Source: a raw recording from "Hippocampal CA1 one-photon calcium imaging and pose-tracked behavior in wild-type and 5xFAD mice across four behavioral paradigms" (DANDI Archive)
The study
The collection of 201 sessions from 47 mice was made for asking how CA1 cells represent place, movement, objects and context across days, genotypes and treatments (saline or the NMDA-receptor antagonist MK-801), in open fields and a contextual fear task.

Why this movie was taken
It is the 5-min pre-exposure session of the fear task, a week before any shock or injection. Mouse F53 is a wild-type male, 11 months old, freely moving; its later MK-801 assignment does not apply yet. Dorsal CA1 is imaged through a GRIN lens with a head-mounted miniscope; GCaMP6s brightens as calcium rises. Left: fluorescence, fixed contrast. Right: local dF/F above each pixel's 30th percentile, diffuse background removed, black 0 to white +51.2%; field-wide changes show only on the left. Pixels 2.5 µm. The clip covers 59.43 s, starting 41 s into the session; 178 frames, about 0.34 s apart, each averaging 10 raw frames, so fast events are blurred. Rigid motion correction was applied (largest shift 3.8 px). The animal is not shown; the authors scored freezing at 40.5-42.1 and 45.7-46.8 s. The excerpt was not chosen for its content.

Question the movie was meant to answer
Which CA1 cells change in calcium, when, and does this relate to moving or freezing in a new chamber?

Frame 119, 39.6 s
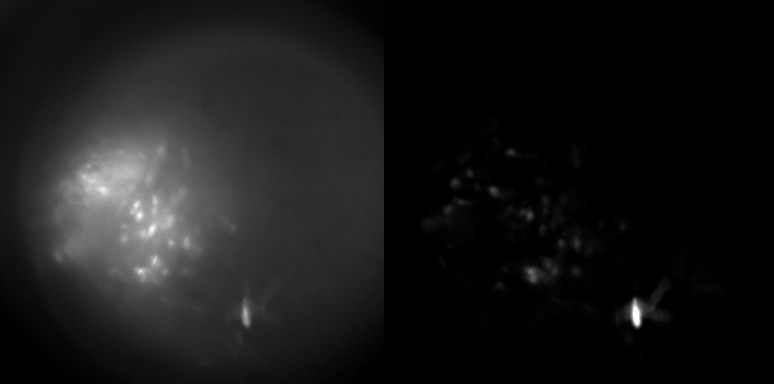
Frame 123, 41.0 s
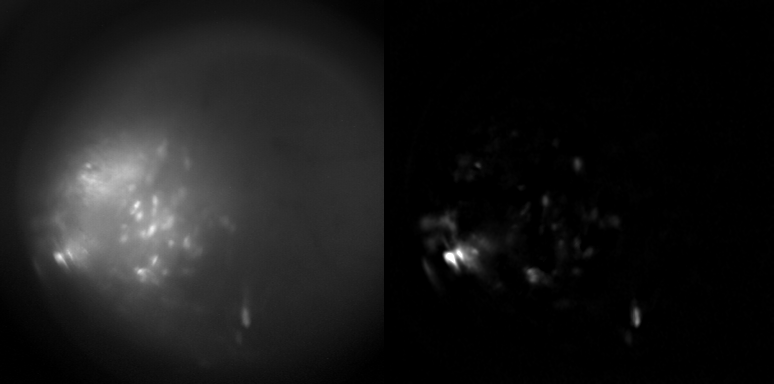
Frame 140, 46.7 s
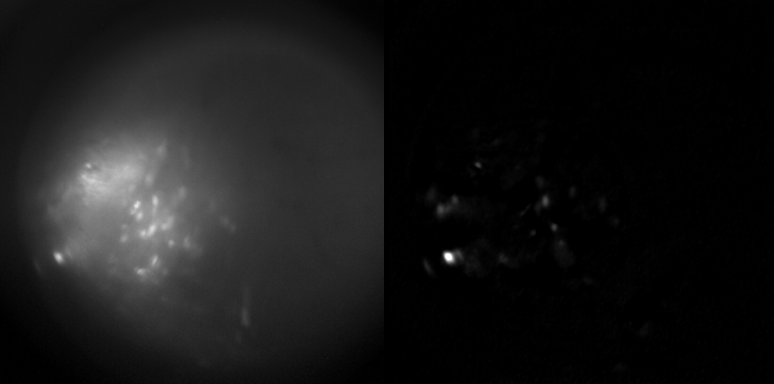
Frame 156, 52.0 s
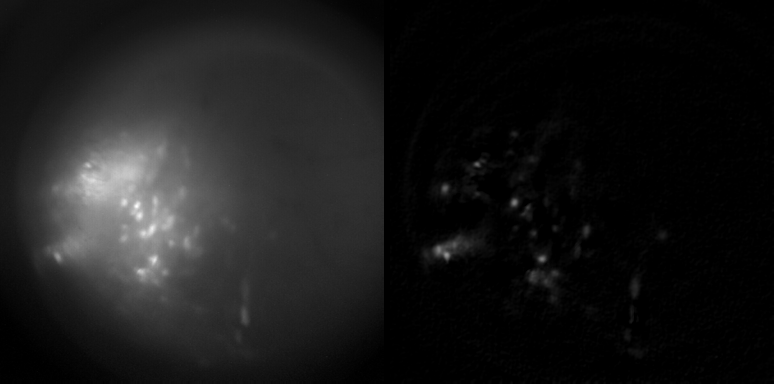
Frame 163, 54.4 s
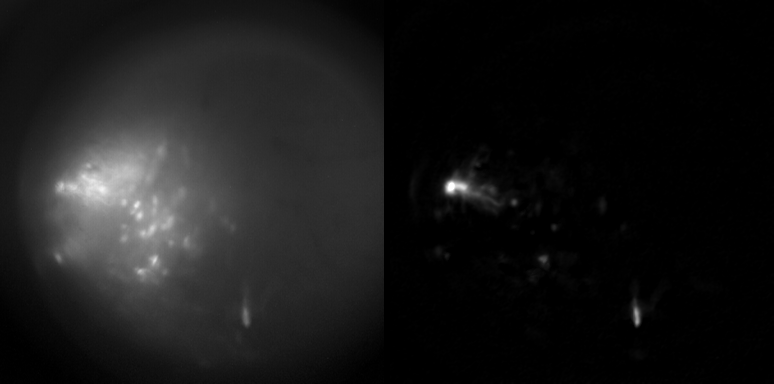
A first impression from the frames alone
Both usual groups fall silent for about 9 s across the two freezing bouts. Seen: before 40 s, upper neurons filling inward processes appear every few seconds. From about 40 to 48.7 s, across both scored freezing bouts and the gap between them, no strong upper process event is visible. The lower cluster, raised for most of 10-41 s, is near baseline from about 42 s and returns near 51 s. The lower margin cell is strongly loaded during much of this time. The notes tested mainly one cell against freezing; the group-level silence is longer than either bout. Inference: this could be a low-mobility network state or one stay in a single place, which would recruit a different set of cells.

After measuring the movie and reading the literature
Upper CA1 cells pause while the mouse slows
For about 8 to 11 seconds around two brief freezes, 16 of 18 tracked spots in one part of a mouse's hippocampus stayed quiet while 27 spots elsewhere were active, but it happened once, and whether stillness, place or chance caused it cannot be told from this clip.

What cannot be tested comes first: the mouse is not visible and no position is supplied, so place and speed cannot be separated, and the clip holds one such episode.

The first reader saw something real in the upper group. From about 40 to 48 s the neurons along the upper margin, which had been filling their inward processes every few seconds, show no strong event. The gap lasts 7.7 to 11.4 s by cut-off, against a next-longest of 1.7 to 3.4 s. Only 2 of 18 upper spots become active; earlier windows average 12.3.

The lower cluster is the weaker half. It falls below 1% from 42.3 to 50.4 s, but it was as low for 8.4 s early on, mostly while the mouse moved, and again in the last 5 s. That meets the reader's own refutation test.

The pause is neither total nor confined to these groups. In all, 29 of 77 spots are active, against a median of 46; outside both groups, 25 of 55 against 35. The margin cell is at its brightest, while mid and right cells are reduced. So I see partial thinning, deepest in the upper group, not a clean exchange of cells.

Could the imaging have produced it? Averaging ten frames blurs fast events but cannot erase seconds of activity. Resting texture and specks stay sharp and still, and the raw panel agrees, so defocus, drift and background removal are unlikely. One-photon projection mixes depths, so spots are not proven single cells, and two margin spots are probably one. The excerpt leaves one slow episode.

Does stillness cause it? The pause covers the slowest eight seconds of the clip, and total activity is then in the lowest 6% of windows. Yet 12 of 18 upper spots are active at 18-22 s, when motion is also low. The upper group's drop in low-motion frames gives p = 0.14, and its chance-gap test ranges from 0.001 to 0.17 by cut-off. In the same mouse's later session the largest upper event comes at motion 64, between two freezes; that session follows shock and drug. In the five other movies the slowest window is not consistently quiet.

My reading, an inference at about even odds, is ordinary place or behaviour tuning with bursty firing stretching the gap; a low-mobility state and chance remain open. The nearest paper I opened, PMC13400744, already shows a state-modulated subset of CA1 cells coding place in immobility. What is left as new is only that the quiet spots cluster along one margin, once. The record reports no such pause, and no source paper was found.

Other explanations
1) Low-mobility state that lowers CA1 activity, upper group most: about 25%. For: the pause covers the slowest 8 s of the clip; total activity in the lowest 6% of windows; mid and right cells also reduced. Against: 12 of 18 upper spots active at 18-22 s; 31 of 77 active while moving at 1.3-9.1 s; upper low-motion test p = 0.14; other movies' slowest windows not consistently quiet (12-70%); later-session event at motion 64. That session follows shock and drug, so it is not a clean control.
2) Chance gap in bursty firing: about 20%. For: null p 0.07, three of four cut-offs not below 0.05; lower cluster equally long low while moving; one episode. Against: one cut-off gives 0.001; the upper gap is about three times the next longest.
3) Defocus, motion, projection or processing: about 5%. Against: stable texture and specks, raw panel agrees, neighbours fire.
4) Glow or inhibition from the margin cell: not supported; margin (14.8%) and upper both high at 18-20 s.

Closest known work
Nearest opened: PMC13400744 (passages): CA1 place cells in head-fixed mice keep encoding location in immobility, driven mainly by a behaviour-modulated subset (81 of 166 cells). Same: a subset active while still, set by place and state. Differs: spikes, head-fixed, no anatomical group going quiet. Left as new: only that quiet spots here cluster along one margin of the field, in one episode.
PMC6989659 (opened, passages): positive and negative speed cells in rat CA1, and cited cells coding place in immobility. Differs: spikes, rats, immobility excluded.
PMC8775446 (opened, two passages): miniscope CA1 place tuning in a novel track; no freezing passage returned.
PMC12405281 (opened, passages): miniscope CA1 in fear conditioning, 5xFAD and wild type; passages seen concern freezing scoring.
PMC12517686, PMC6608968 (not opened; abstract openings): CA1 ensembles in immobility and locomotion in novelty; CA1 cells more active when conditioned mice freeze a lot.

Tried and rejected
Needed tests. Not possible: regression on position and true speed, or on the rest of the session (only 2-s motion means and a 59-s excerpt). Done: defocus, drift and repeated frames, not found; raw panel shows the same dip; margin-cell glow rejected by 18-20 s. Against a motion account: upper vs motion rho 0.23, p 0.23; lower 0.31, p 0.09; group shift p 0.14. The method detects a motion relation where one is visible: margin cell rho -0.63, though bins are autocorrelated. Whole-field mean vs motion in this clip is rho 0.27; its shift p printed 0.00, so some field-wide link is not excluded. Withdrawn: my earlier suggestion of a clean replacement by other cells, because mid and right cells also fall. The later-session upper trace was distorted by one steadily bright spot, masked in a check. A check failed on a software option.

